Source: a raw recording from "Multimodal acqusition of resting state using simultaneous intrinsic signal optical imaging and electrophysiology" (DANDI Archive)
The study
Sensorimotor cortex of two anesthetized squirrel monkeys was recorded at rest over 35 sessions, with intrinsic signal optical imaging and a 32-channel linear electrode array running together, so that spontaneous blood-related fluctuations can be compared with local neural activity.

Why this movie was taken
It is one session of that collection, not chosen for what it shows, and may be uneventful. Adult male monkey W (6 years), array at a motor/premotor site, no stimulus. No dye: 630 nm light reflected from the cortical surface. Left: still reference photo of surface vessels, contrast-stretched and repeated in every frame. Right: reflectance change (dR/R), already processed by the authors and apparently filtered to slow fluctuations; mid-gray is none, darker usually more deoxygenated hemoglobin, brighter less. Fixed contrast, -0.054% to +0.054%. Harsh black-and-white speckle is likely glare, electrode or noise. Excerpt: raw frames 1233-1552 of 1810, recorded at 2 per second, two averaged per frame, so 160 frames 1 s apart (clip time 0-159 s); 0.7 px smoothing, no motion correction by the preparers. Scale not recorded; view may be rotated or mirrored. Single cells are not resolved, and the electrode signals are not shown.

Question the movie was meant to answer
How, if at all, does reflectance vary over the cortical surface and its vessels at rest, in space and time?

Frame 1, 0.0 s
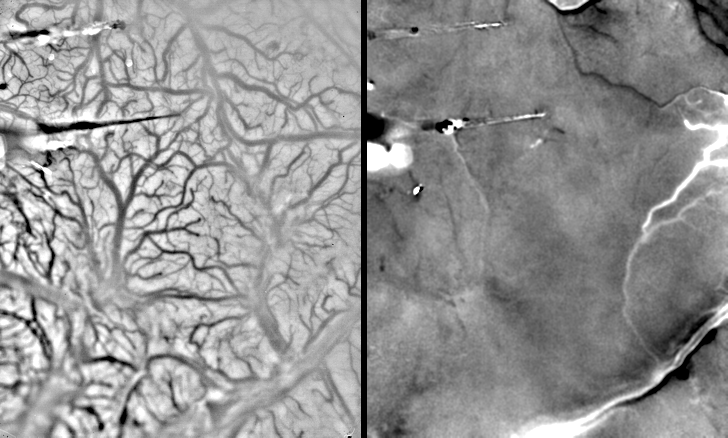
This is living sensorimotor cortex, where neurons, astrocytes and vessels share one oxygen economy. Pial arteries spread over the surface and send branches down into the tissue, capillaries unload oxygen to the cells, and veins collect the darker blood. At 630 nm deoxyhemoglobin absorbs far more light than oxyhemoglobin, so oxygenation changes should show best in veins and capillary beds and least in arteries, whose blood stays nearly saturated. The reference photo shows fine branches converging on wider vessels, but its stretched contrast pales the wide ones, so shade alone does not tell artery from vein. Arterial tone normally drifts even at rest, through vasomotion, systemic pressure and breathing, and local neural activity. The recording asks how these influences are patterned with no stimulus.

At this moment the vessels depart from baseline far more than the tissue. The large trunk in the lower corner and a branching vessel joining its neighborhood are strongly bright, consistent with less deoxygenated hemoglobin, from better-oxygenated or less blood. Another thin surface vessel nearer the top is dark, so the vessels are not all in the same phase. Dark margins alongside the bright trunk could be unmixed streams of darker blood, a caliber change or slight brain movement. Between vessels, the parenchyma stays near baseline with weak, broad light and dark patches, perhaps local differences in capillary oxygenation. One frame cannot show whether these are fluctuating. The field's average is held almost constant in this processed recording, so bright and dark mean relative to the rest of this cortex, and a swing shared by all of it would be invisible. The probes and glare near the array carry no hemodynamic information.

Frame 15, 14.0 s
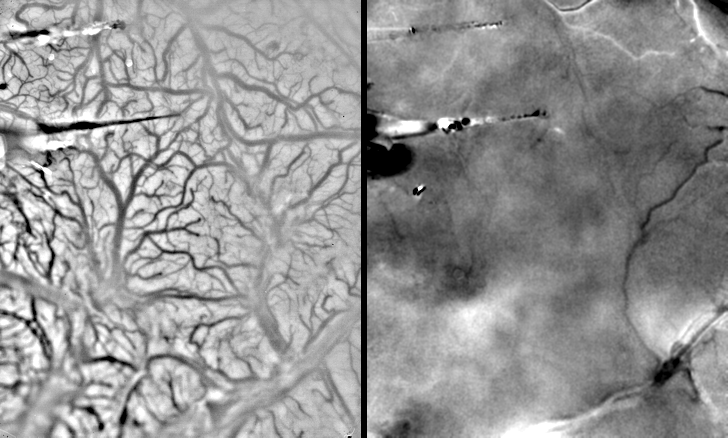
The veins are carrying changing blood oxygenation, and different drainage territories do so out of phase. Along the branching vein near the large trunk, the upstream tributaries lose their bright signal first, by about 7-9 s, while the stretch nearer the trunk stays bright. Darkening then appears upstream by 12 s and reaches the junction by 14 s. That order fits better-oxygenated blood being followed downstream by more deoxygenated blood, though staggered changes in local inflow could look similar.

Meanwhile, the neighboring venous tree below the array also changes in drainage order. Its probe-side limb is already bright at 0-1 s and peaks near 6 s; the stem and outflow peak near 8-9 s as a second limb joins, and the tree fades by 12-13 s. The thin vessel near the top reverses from dark to bright. Parenchyma changes more weakly and broadly, ending darker above the venous confluence and brighter below it.

Regional arteriolar tone probably drives these shifts by changing oxygen delivery relative to use; whether neurons, vasomotion or systemic pressure set it cannot be told here.

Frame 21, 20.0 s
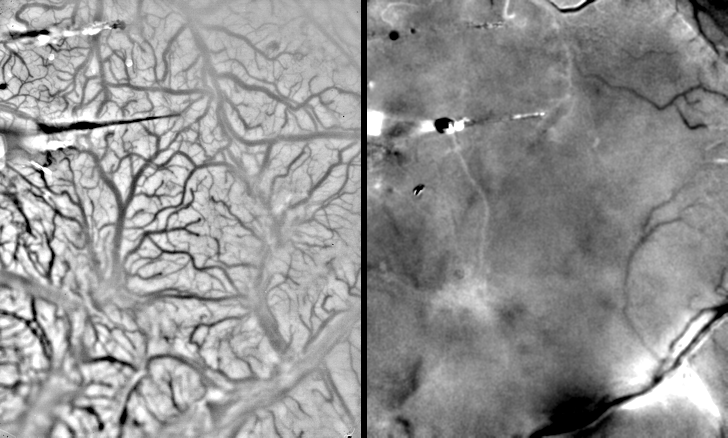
The venous territories move on to the next phase of their oxygenation cycle, and again the change runs with the expected drainage. In the branching vein near the large trunk, dark blood peaks around 15-16 s. Its far tributary then loses its darkness, turning bright only at its outer end near 18 s before that fades, while a second tributary darkens from about 17 s and the lower stretch stays dark. The tissue between these branches lightens by 20 s while the vein remains dark, as if capillary oxygenation recovers before its blood reaches the vein, or as if the vein drains other beds.

Below the array, the venous tree's limb brightens near the probe at 17 s, and the signal extends down the stem to the confluence by 19-20 s, consistent with better-oxygenated blood moving downstream. The vein near the top does the opposite, darkening from its outer tributaries inward by about 17 s.

The trunk's lower segment switches from bright to strongly dark, perhaps as deoxygenated blood arrives, but its opposite-signed margins suggest that unmixed streams, movement or caliber change contribute. Territories evidently keep separate phases; the neural contribution remains unknown.

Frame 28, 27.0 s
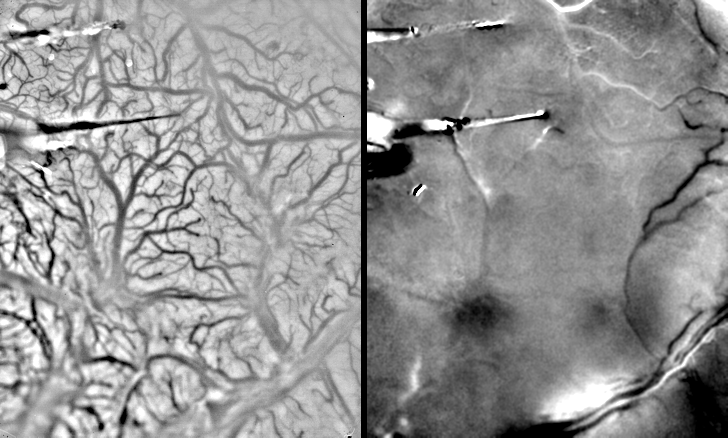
Small patches of parenchyma are now losing oxygenation relative to their neighbors, probably because capillary supply has dipped below use there. The venous confluence below the array reverses from bright to dark by 22-24 s, and a second focus to its side deepens over the same seconds. A third, farther up, fades by 27 s. A narrow wedge of tissue beside the lower branching vein darkens from 21-22 s, although most of the tissue between that vein and the trunk stays light. Such discrete foci point to local arteriolar control or unseen local neural activity, but they cannot exclude a systemic swing, because change shared by the whole field is not preserved here.

In the branching vein, the upper tributaries darken most, from 24 s, again upstream of the lower stretch. In the array's venous tree, the probe-side limb darkens from the probe end by 25-27 s and the lower stem turns faintly dark, while only the limbs' junction is bright, as if darker blood follows a short better-oxygenated stretch.

The top vein brightens at its inner end while its outer branches stay dark, which weakens my earlier inward-travel reading. The trunk's flanks swap sign, consistent with movement, caliber change or shifting blood streams.

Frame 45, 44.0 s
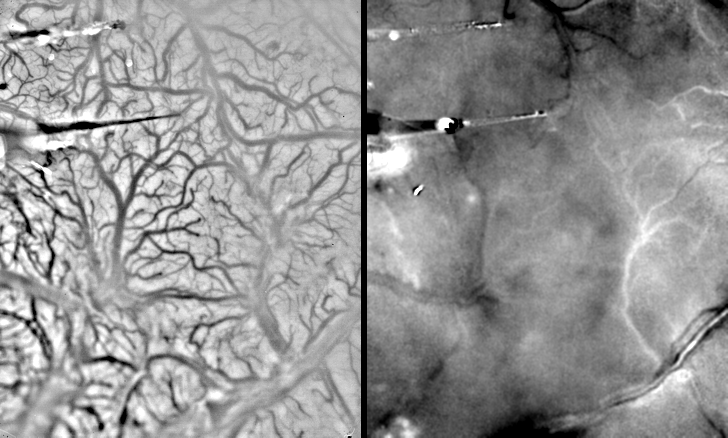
The branching vein swings from deoxygenated to better-oxygenated blood, and its tributaries recover at different times. One far tributary turns bright by 33 s while the stem is only losing its darkness. The stem brightens clearly by 41 s as a second branch joins, and most by 44 s, when several branches converge bright. This fits mixing: a stem carries the flow-weighted oxygenation of all its feeders. Pial venous blood usually moves at millimeters per second, so this sequence of about ten seconds is probably too slow for one parcel of blood in transit; my earlier downstream-travel readings leaned too far that way.

Parenchyma beside the stem darkens around 30-38 s, then lightens as the stem brightens, suggesting oxygen supply overtakes use locally. The array's venous tree instead brightens at 30-33 s and darkens by 44 s, while its confluence focus shrinks. The top vein's inner branches darken from 41 s, before its outer branch fades. Such offsets show that territories differ in phase, but they do not argue against a systemic swing, because change shared by the whole field is missing from this recording. Arteriolar tone and neural drive also remain unseparated.

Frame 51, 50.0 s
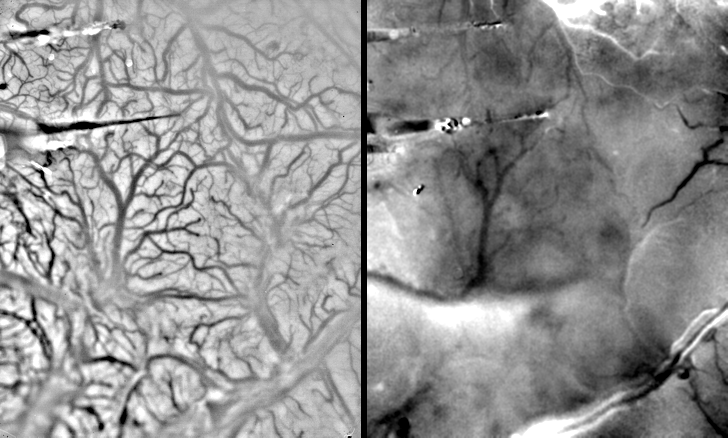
Neighboring territories now move in opposite directions, although some opposition is built in because the field's average is held constant. The branching vein's better-oxygenated phase peaks around 46 s and fades by 50 s. One upper tributary darkens from 46 s and is strongly dark by 48-50 s, while the stem keeps a weakening bright signal, as expected if deoxygenated inflow is diluting oxygen-rich blood from its other feeders. Tissue beside the stem loses brightness over the same seconds, suggesting the oxygen surplus is ending there too.

The array's venous tree deoxygenates through both upper limbs and its stem. Dark foci beside its confluence join into a band by 49-50 s, while parenchyma just below brightens sharply. Such a steep border could separate arteriolar supply domains, but movement or caliber change could exaggerate it along the vessel.

The top vessel's upper branch brightens along its whole length within about a second, at 46-47 s, as the large vessel at its thick end turns bright, while the inner branches stay dark. The change is too nearly simultaneous to show a flow direction, and it suggests that this branch and the inner ones drain differently supplied beds. Local arteriolar control remains likely but unproven.

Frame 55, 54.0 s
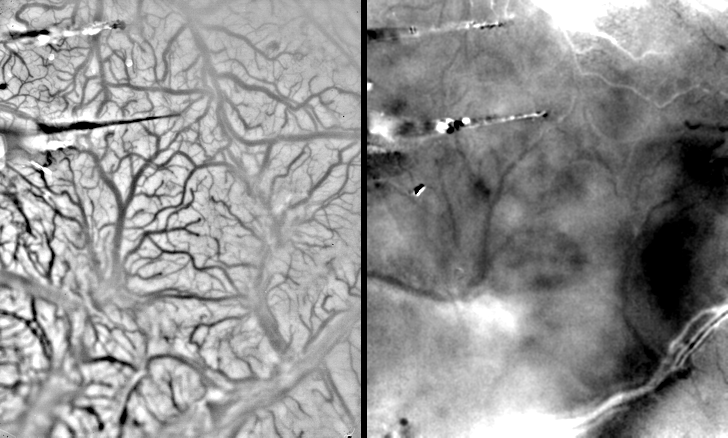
Tissue oxygenation falls sharply in the territory beside the branching vein near the large trunk. Parenchyma between its stem and the trunk turns from light at 50 s to near or below the display's floor by 53-54 s, and a second focus forms around the outer fork of the upper tributary from 53 s. The stem loses its bright signal over the same seconds and ends only mildly darker than its margins, so neither clearly leads. The upper tributary, however, was dark before the tissue around it, and its lower stretch fades as that tissue deepens, so no single tissue-to-vein order holds.

The stem borders the lower patch, which suggests neighboring supply territories behaving separately. Arteriolar constriction, a local burst of neural oxygen use, or a rise in blood volume could each darken tissue at 630 nm; a slight surface tilt or fluid shift could also produce so smooth a change.

The array's venous tree meanwhile loses its darkness, and tissue around the top vessel brightens. Because the field's average is held constant, a patch this dark must be offset by brightening elsewhere, so this opposition is not evidence against a systemic drop.

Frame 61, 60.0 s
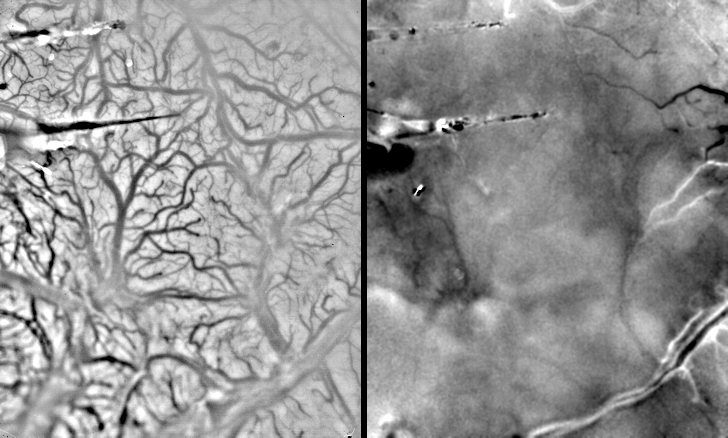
Tissue oxygenation is probably recovering between the branching vein and the trunk, and the vein's stem recovers with it. The parenchymal patch stays deepest through 56 s, then shrinks and is only mildly dark by 60 s, when the stem remains as a fading dark line. Neither clearly leads the other. Two upper tributaries brighten from 57 s, strongly by 60 s, up to the junction, ahead of the stem. That order fits drainage, with other, darker feeders still holding the stem's mixture down.

The top vessel swings the other way, darkening in its outer stretch from 57 s and its inner stretch by 60 s. Below the array, the tree's main stem fades to neutral, while a parallel vein and the tissue beside it darken.

Broad bright regions at the field's edges fade as the dark patch recovers. Holding the field's average constant would link the two in just this way, so that synchrony is weak evidence for a surface tilt or fluid shift, while the selective tributary reversals still favor local oxygenation changes. Slow filtering may exaggerate rebounds.

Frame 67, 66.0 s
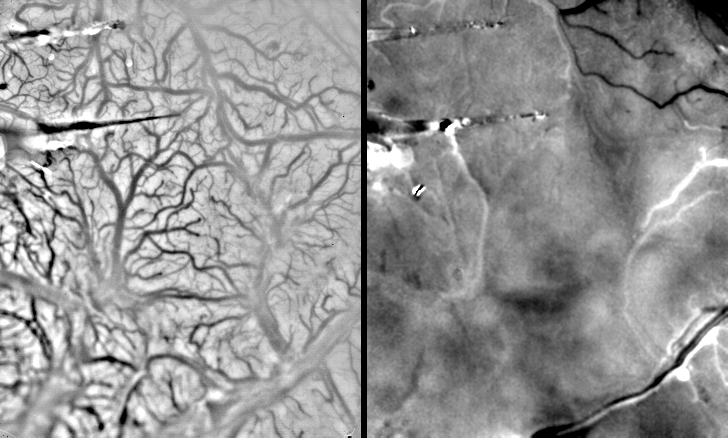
Better-oxygenated blood probably moves through two venous trees, each time from upstream. In the array's tree, the limb beside the probe brightens at 61 s, the signal enters the stem by 63 s, and it reaches the confluence by 64 s. This quick, ordered advance fits blood transit better than the slower sequence near 44 s, though the missing scale prevents a speed estimate. The parallel vein stays dark until 62 s and lightens separately.

In the branching vein, the stem now follows its tributaries: it turns bright by 62-63 s, then weakens by 66 s.

The top vessel darkens along its outer branches first, then to its thick end by 63 s, and surrounding tissue darkens afterward. Beside the array's confluence, a diffuse focus deepens from 63 s just as the stem brightens. Local supply or oxygen use therefore still seems to differ between neighboring territories.

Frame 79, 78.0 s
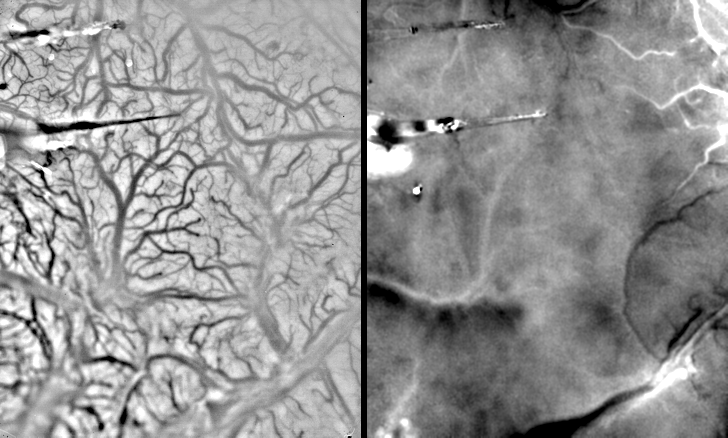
Deoxygenated blood probably replaces better-oxygenated blood in the branching vein, starting upstream. Its upper tributaries lose their bright signal by 70 s and are dark by 72 s; the stem begins to darken at 74 s and is dark down to the trunk by 76 s. Tissue beside the stem is still bright at 72-74 s and darkens only by 78 s, so this swing begins upstream rather than in the adjacent tissue. The stem probably reports more distant capillary beds feeding its tributaries. One tributary already turns bright at its outer end by 78 s, starting another phase.

The top vessel reoxygenates from its outer branches by 72-74 s, spreading inward, as venous drainage would predict. In the array's tree, the probe-side limb fades while another limb brightens.

The outflow below that tree carries a bright band along the side where the stem enters from about 70 s, with darkness along its other side and in tissue beyond by 72 s. Blood from separate tributaries probably runs there in parallel, poorly mixed streams, and the trunk's paired bands, which also rearrange, may have the same cause. Movement or a pressure-related caliber change could add to both.

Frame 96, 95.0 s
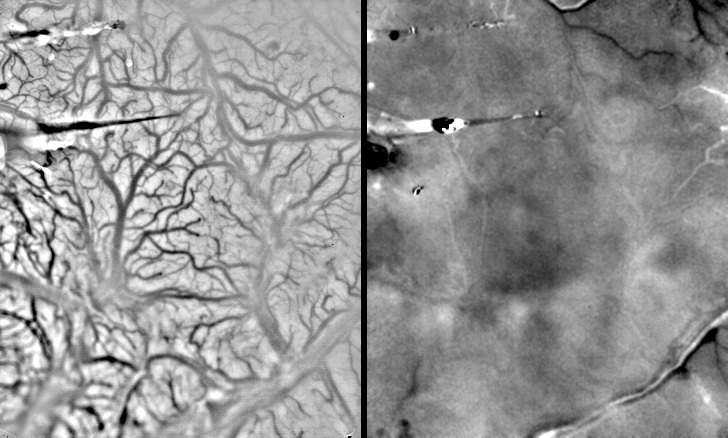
The tissue again reoxygenates before the vein beside it. Parenchyma between the branching vein's stem and the trunk turns bright by 84 s and peaks near 86 s, while the stem stays dark, fading by 89 s and nearly vanishing by 92 s. This resembles the order near 20 s. Local supply may rise before the stem's mixed inflow recovers, or the stem may simply drain other beds, since it darkened ahead of this tissue in its last swing.

Two parenchymal foci beside the array's confluence deepen at 81 s and dissolve by 86 s. New foci appear just above them by 89 s, join by 92 s, then spread upward, probably as supply falls below use in adjoining patches. The array's limbs darken around 84 s and recover before that spread, so this tissue and these veins are not in step.

The top vessel's inner and upper branches deoxygenate from about 83 s while its lower branch stays bright, then weakens, suggesting separately supplied beds. The confluence's bright outflow and dark flank fade together, and the trunk keeps narrow paired bands, consistent with parallel blood streams, movement or caliber change.

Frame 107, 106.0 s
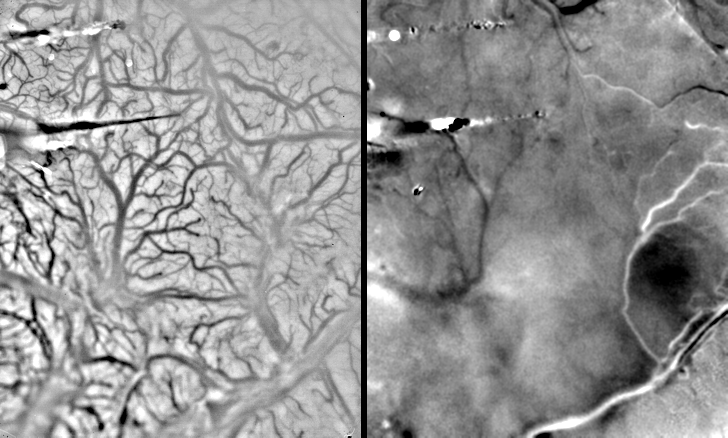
The tissue between the branching vein and the trunk completes a fast oxygenation swing, and the vein does not follow it in step. This parenchyma brightens by 97-99 s, fades by 102 s and is deeply dark by 106 s, while the stem brightens from 97-99 s and still carries better-oxygenated blood along the patch's edge. Capillary supply may have risen, then fallen below use, before the vein's mixed blood responded, or the stem may drain other beds; a volume increase could also darken the patch.

In the array's territory, the tissue focus above the confluence fades from 99 s as the vein deoxygenates, so tissue and vein are out of step there too. The vein's darkening starts in the outflow by 96-97 s and reaches the limbs by 103-106 s. The branching vein's tributaries likewise brighten outward from their junction after 102 s. Both sequences oppose drainage, so staggered capillary supply explains them better than blood transit.

The trunk's lower segment turns bright from 100-102 s as a band continuous with the bright stem, probably the stem's oxygenated inflow running along its own side of the trunk, though the reversing flanks keep movement or caliber change possible.

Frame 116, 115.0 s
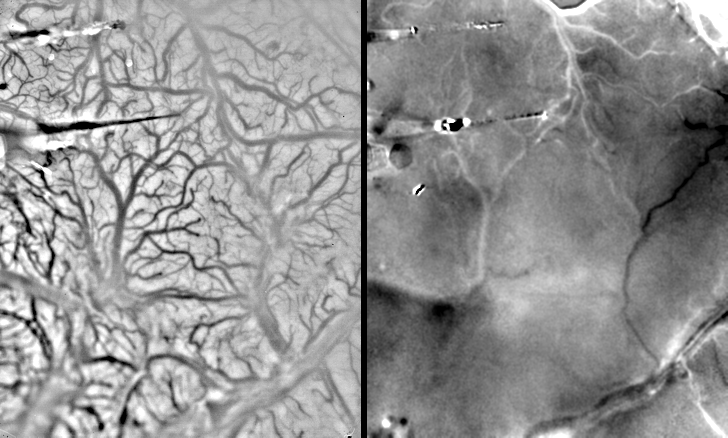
Deoxygenated blood replaces better-oxygenated blood in the branching vein, this time in the order drainage predicts. Its outer upper tributary is dark by 112 s while the stem is nearly neutral; the stem is dark by 114 s and both deepen by 115 s. The tissue patch beside the stem, darkest around 106-108 s, dissolves by 114 s while the stem darkens, so the two are out of step. Tissue around the upper tributary darkens as that patch recovers, suggesting the supply deficit has shifted upstream rather than ended.

The array's tree does the opposite: its limbs lose their darkness by 110 s, and limbs and stem are bright by 114 s. The focus at its confluence is deepest at 110-113 s and then shrinks. The top vessel's main stem brightens by 112 s and its branches by 115 s.

These nearly simultaneous, opposite reversals need not reflect a shared driver acting unevenly on arterioles. With the field's average held constant, a fall in one large territory must appear beside a rise in another. The relative timing is real, but neither systemic pressure nor independent territories can be inferred from it. The trunk also reverses by 114 s, so movement may contribute.

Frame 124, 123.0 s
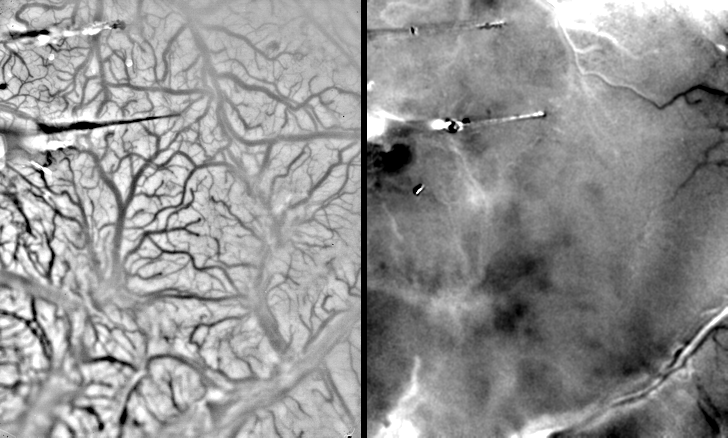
Deoxygenated blood enters the array's venous tree through a side tributary while the limbs and stem still carry better-oxygenated blood. The tributary darkens down to the confluence by 118 s, and the outflow darkens with it, keeping a bright margin on the stem's side through 120 s. This may be laminar flow, with two poorly mixed streams side by side, which would explain some of the bright-and-dark flanks I attributed to movement or caliber change.

Parenchymal foci around the tributary appear from 119-120 s and by 122 s spread into broad dark patches that absorb its outline, so here vein leads tissue. Tissue around the limbs' junction and the confluence brightens, probably as local supply rises.

The branching vein recovers: its stem fades after 120 s and is near neutral by 122 s, leaving only outer tributaries dark. The top vessel's outer branch deoxygenates from 117 s, working inward as drainage predicts, while its thick end stays bright.

These changes build smoothly over several seconds across distant territories, so a slow pressure or fluid change could contribute, but no abrupt movement is evident.

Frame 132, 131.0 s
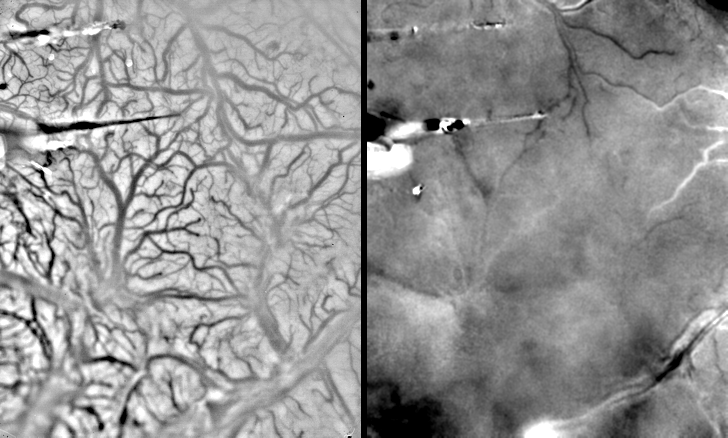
Deoxygenated blood enters the top vein and the array's tree together, while the branching vein's upper tributaries swing the other way. The top vein darkens in its inner twigs beside the probe tip by 127 s and along its stem to the thick end by 130 s, the order drainage predicts. Its lower outer branch turns bright by 126 s without rescuing the stem, as if the darker feeders dominate the mixture.

In the array's tree, darkness starts at the limb junction at 127 s, fills both limbs by 130 s and only faintly reaches the stem. Parenchymal foci beside its confluence dissolve meanwhile, so local supply probably recovers as the limbs drain other, depleted beds.

Tissue between the branching vein and trunk darkens by 126-128 s, along with the lower stem, then largely recovers by 131 s.

Opposite corners flip from bright to dark together by 130-131 s, so a fluid or tilt change may contribute; the thin-vessel reversals are harder to explain that way.

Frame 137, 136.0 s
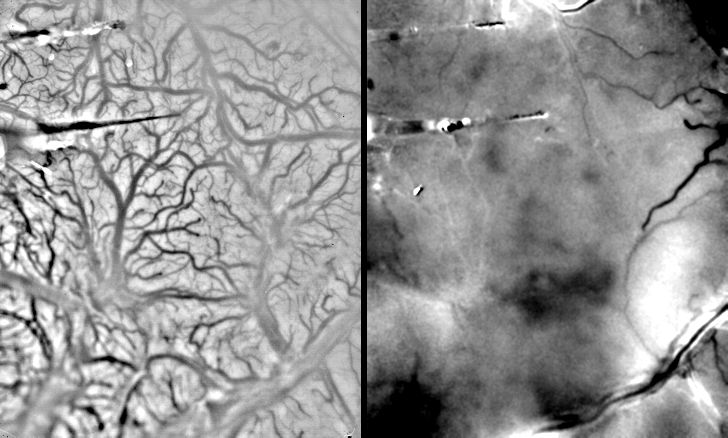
Neighbouring cortical territories separate sharply in oxygenation, probably because capillary supply rises in one and falls below use in the next. Parenchyma between the branching vein's stem and the trunk loses its dark focus by 132-133 s and is very bright by 136 s, ending abruptly at the stem, which turns from neutral to a thin dark line. The stem therefore does not report this tissue and probably carries blood from beds farther upstream. Across the stem, a parenchymal band beside the array's confluence deepens from 133 s, while the array's limbs lose their darkness by 135 s, so those limbs probably drain other beds.

The outer tributary swings from bright at 131 s to mildly dark at 133 s and strongly dark by 136 s, most at its thick outer end. The stem shows little of the bright phase and only faint darkening, and the tributary's signal ends where it meets the wider vein. In earlier swings tributary and stem carried one continuous signal, so it probably still feeds the stem, with other feeders diluting its blood or its stream running out of sight below.

The trunk's dark core and bright flank strengthen alongside the patch, so a surface shift may exaggerate it.

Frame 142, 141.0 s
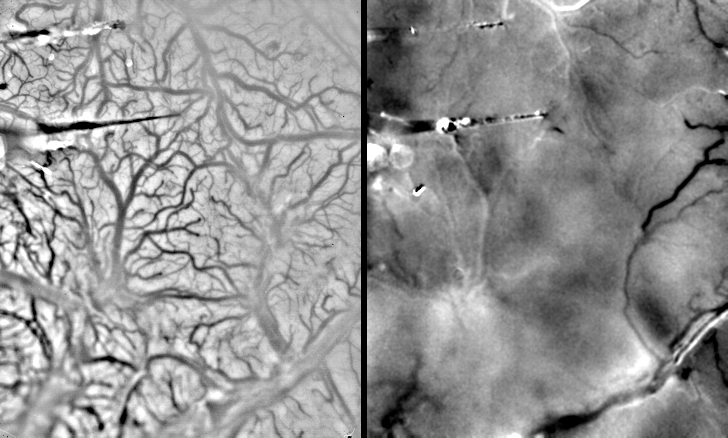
Oxygenation differences between neighbouring territories are collapsing, and a new local deficit is opening. Parenchyma between the branching vein's stem and the trunk steadily loses brightness, then a compact focus near the trunk darkens from 139-140 s and is deep by 141 s, as if local supply has fallen below use there first. The stem darkens over the same seconds and never takes on the tissue's bright phase, again as expected if it drains more distant beds. The outer tributary stays strongly dark, and its end nearly meets the darkening stem, which fits deoxygenated blood now passing from tributary into stem.

Better-oxygenated blood now probably fills the array's tree: limbs, stem and confluence brighten from 137-138 s, joined by a side tributary crossing the fading parenchymal band. The top vein's thick end and twigs brighten too, while tissue beside its lower stem darkens.

The trunk's core splits into bright and dark bands and the dark corners fade; parallel blood streams, movement, caliber or fluid changes may contribute.

